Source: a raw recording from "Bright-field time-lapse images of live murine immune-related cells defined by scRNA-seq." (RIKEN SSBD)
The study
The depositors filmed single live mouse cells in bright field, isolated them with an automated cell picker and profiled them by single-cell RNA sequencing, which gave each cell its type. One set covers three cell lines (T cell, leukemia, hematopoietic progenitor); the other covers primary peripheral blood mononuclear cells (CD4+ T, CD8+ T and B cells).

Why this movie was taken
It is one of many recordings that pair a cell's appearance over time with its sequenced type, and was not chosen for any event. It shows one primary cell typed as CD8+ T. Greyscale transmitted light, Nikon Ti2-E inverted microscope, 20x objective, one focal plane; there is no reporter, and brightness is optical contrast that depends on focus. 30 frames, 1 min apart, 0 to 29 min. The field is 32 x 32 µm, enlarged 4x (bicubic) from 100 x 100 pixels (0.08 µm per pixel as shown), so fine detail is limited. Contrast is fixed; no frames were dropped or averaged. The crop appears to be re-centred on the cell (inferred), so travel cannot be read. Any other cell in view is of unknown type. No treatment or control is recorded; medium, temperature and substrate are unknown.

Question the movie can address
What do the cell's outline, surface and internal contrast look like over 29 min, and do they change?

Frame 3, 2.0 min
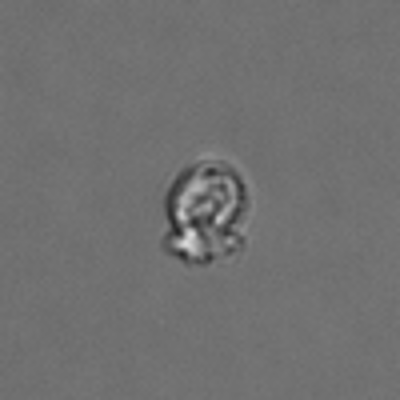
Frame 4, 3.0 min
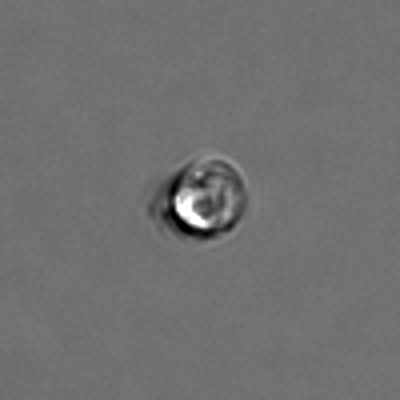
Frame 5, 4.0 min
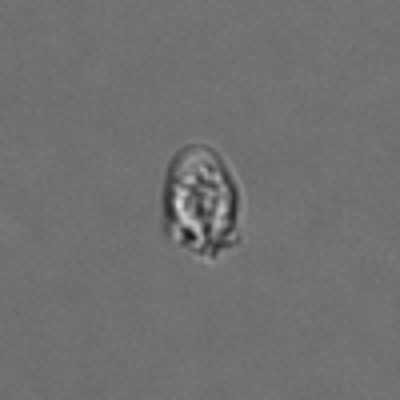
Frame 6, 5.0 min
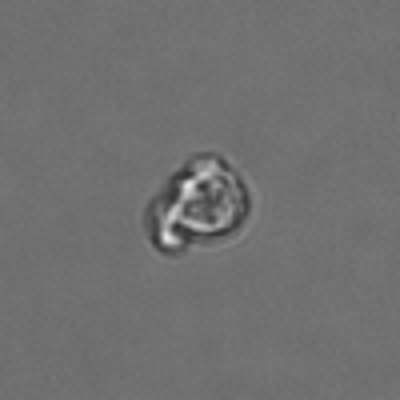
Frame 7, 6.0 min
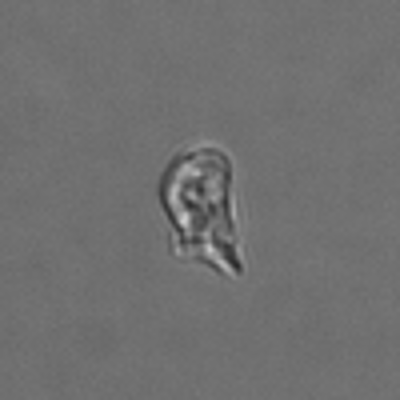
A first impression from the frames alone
A slow polarity axis may underlie the fast shape changes, with one late reversal. The notes call polarity brief and repeatedly rebuilt. Reading every frame for the direction of the folded region suggests more order. From 2 to 16 min the skirt, ragged end, lobe, tail or knobs lie toward the same half of the field in nearly every frame (2, 4, 5, 6, 7, 8, 10, 11, 12, 13, 14, 15 and 16 min). The clear exceptions are 3 and 9 min. When a smooth dome is present (4, 6, 7, 8, 11, 13 and 15 min), it points the opposite way. The arrangement returns after the rounding at 3 and 9 min. From 17 min, folds, tufts or lobes are mostly on the other half (17, 18, 19, 24, 25, 26 and 27 min), less strictly, with contrary folds at 21 and 28 min. The cell could therefore keep a polarity memory for about 14 min while its shape collapses and reforms each minute, then reverse or turn. Known biology allows this: a dome front and contractile uropod can persist while protrusions turn over. An external bias such as flow, a substrate attachment point or a gradient could do the same. The direction counts come from the frames; memory and front-rear identity are inference, and the grouping is post hoc.

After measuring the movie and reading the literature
T cell's ragged side persists, then scatters
A single mouse CD8+ T cell kept its ragged edge on the same half for about 14 minutes despite changing shape every minute, then became rounder with folds in scattered directions, while it kept travelling in one straight line with no reversal.

The reader proposed that this CD8+ T cell keeps a slow polarity axis beneath fast shape changes and reverses it late. The first half is partly supported in this one cell; the reversal is not.

What counts against it comes first. Two automatic outline measures did not reproduce the cluster; one failed its own round-cell control. The result rests on my eye, and I had seen the movie. The test that would separate cell polarity from drift, neighbours in the uncropped field, cannot be run.

Scored twice in rotated, mirrored and shuffled frames, the folded region lay in the lower half in 15 of 15 frames from 2 to 16 min (R 0.81 and 0.78). The exceptions at 3 and 9 min point sideways. Within the window, direction jumps a median 63 degrees per minute and order carries no information: a constant bias with scatter.

From 17 min the folds scatter (R 0.14-0.37), where an equally tight reversal would give at least 0.64. Four clear late frames lean weakly upward, not significantly. The cell is rounder (aspect ratio 1.27 to 1.12). Loss of bias describes this better than reversal.

The faint background registers in 29 of 29 steps. The cell travels about 214 um almost straight, heading 173 then 170 degrees. It does not turn, and the dome trails. In two motile CD8+ cells the ragged end also leads (7 of 7 and 13 of 14 frames), and step fluctuations follow it, significantly in one. In this cell they do not, and it moves faster once round. In the CD4+ cell plate7_52 the folds mostly trail. So the reader's dome front is unsupported, and the folded side may be the front, but much of the travel is probably passive: two very different plate-2 cells share one mean velocity. Stepwise correlations between movies are weak or negative, so shared drift is itself inference.

Cropping hides neighbours and re-centres the cell, but translation alone registers every step, so crop rotation is unlikely to have made the cluster. There is no averaging. One focal plane and optical shading can fake edges, though early shading points away from the folds. Minute sampling cannot show whether polarity collapsed between frames, which memory would require.

The nearest opened paper, PMC2808253, already describes stable T cell axes and transient protrusions when stability is lost. The record reports nothing and no accompanying paper was found. What is left is one cell's bias and its loss: an ordinary, weakly polarised lymphocyte that rounds up.

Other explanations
1. External bias (flow, drift, sample motion) sets the fold axis, about 25%. For: fold mean equals travel direction; two plate-2 cells, one a near-featureless sphere, have almost the same mean vector, (21.6,11.4) and (22.0,11.1) px/min, implying shared motion; both plate-8 cells move down. Against: the bias goes at 17 min while travel continues, faster; plate7_52 moves nearly the same way with folds on the other side; plate7_70 hardly moves while plate7_52 on the same plate does, so motion is not shared everywhere. Needs uncropped neighbours: cannot be run.
2. Sub-case of the best explanation: folded side is an active leading lamella driving the travel, about 15% as the main driver. For: sister CD8+ cells lead with the ragged end, and their step fluctuations follow it (7.4 px, p=0.03; 9.0 px, p=0.06). Against: the same test is null here (0.9 px, p=0.38 at 2-16 min; 0.04 px overall), and the rounded cell travels faster.
3. True reversal at 16-18 min, about 5%. Against: late R 0.14-0.37, no turn; the weak clear-only tendency upwards (n=4) is for it.
4. Scoring or optical artefact, about 10%. Crop rotation is unlikely (translation alone registers every step). The early brightness dipole points up (14 deg, R=0.51), opposite to the folds. Scorer expectation is not excluded.
The rest is unassigned; rival 2 overlaps the best explanation.

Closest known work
PMC2808253 (nearest; opened at passages): T cells hold a stable lamellipodium-uropod axis that sets migration; with microtubules disrupted, small uropod-like protrusions form transiently and cells turn often. Same: persistent axis versus unstable polarity. Differs: CCRF-CEM line, chemokine or ICAM-1, marked uropods, drugs. Left as new: only minute-by-minute fold angles of one blood CD8+ T cell with no recorded stimulus, with bias then scatter.
PMC7028084 (opened at passages): primary mouse CD8+ effector T cells; polarised cells migrate, rounded ones do not; leading-edge blebs on Arp3 loss. Differs: knockdown, activated cells, collagen.
PMC3212573 (opened at passages): suspended Dictyostelium keep protruding and swim persistently at about 3 um/min. Differs: organism, speed, rearward side bumps.
PMC10553818 (abstract only): HL-60 cells balance one axis against reorientation. Differs: optogenetics.
PMC12148041 (abstract only): Drosophila fat body cells swim by actomyosin waves. Differs: organism, cell type.

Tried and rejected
Centroid-offset tail vector: median 0.21 um, pointed at the narrow dome in several frames; agreed with blind angles in 7/12. Outline fold mass: 16/24 agreement, failed its round-cell control. Matching background mosaics between movies: no pair clearly exceeded the null, so travel relative to camera or substrate is undecided. Stepwise displacement correlation between movies: weak in plate 2 (dx rho 0.37, p=0.049; dy p=0.21), negative in plate 8 (dx rho -0.45, p=0.03; dy p=0.56), against tightly shared step motion; plate8_91 has 6 unreliable steps. Residual step against fold angle: null here and in plate7_52, positive in plate2_23 and borderline in plate8_91, which serve as its positive control. First registration with a 25-px limit clipped shifts; widened to 55 px.

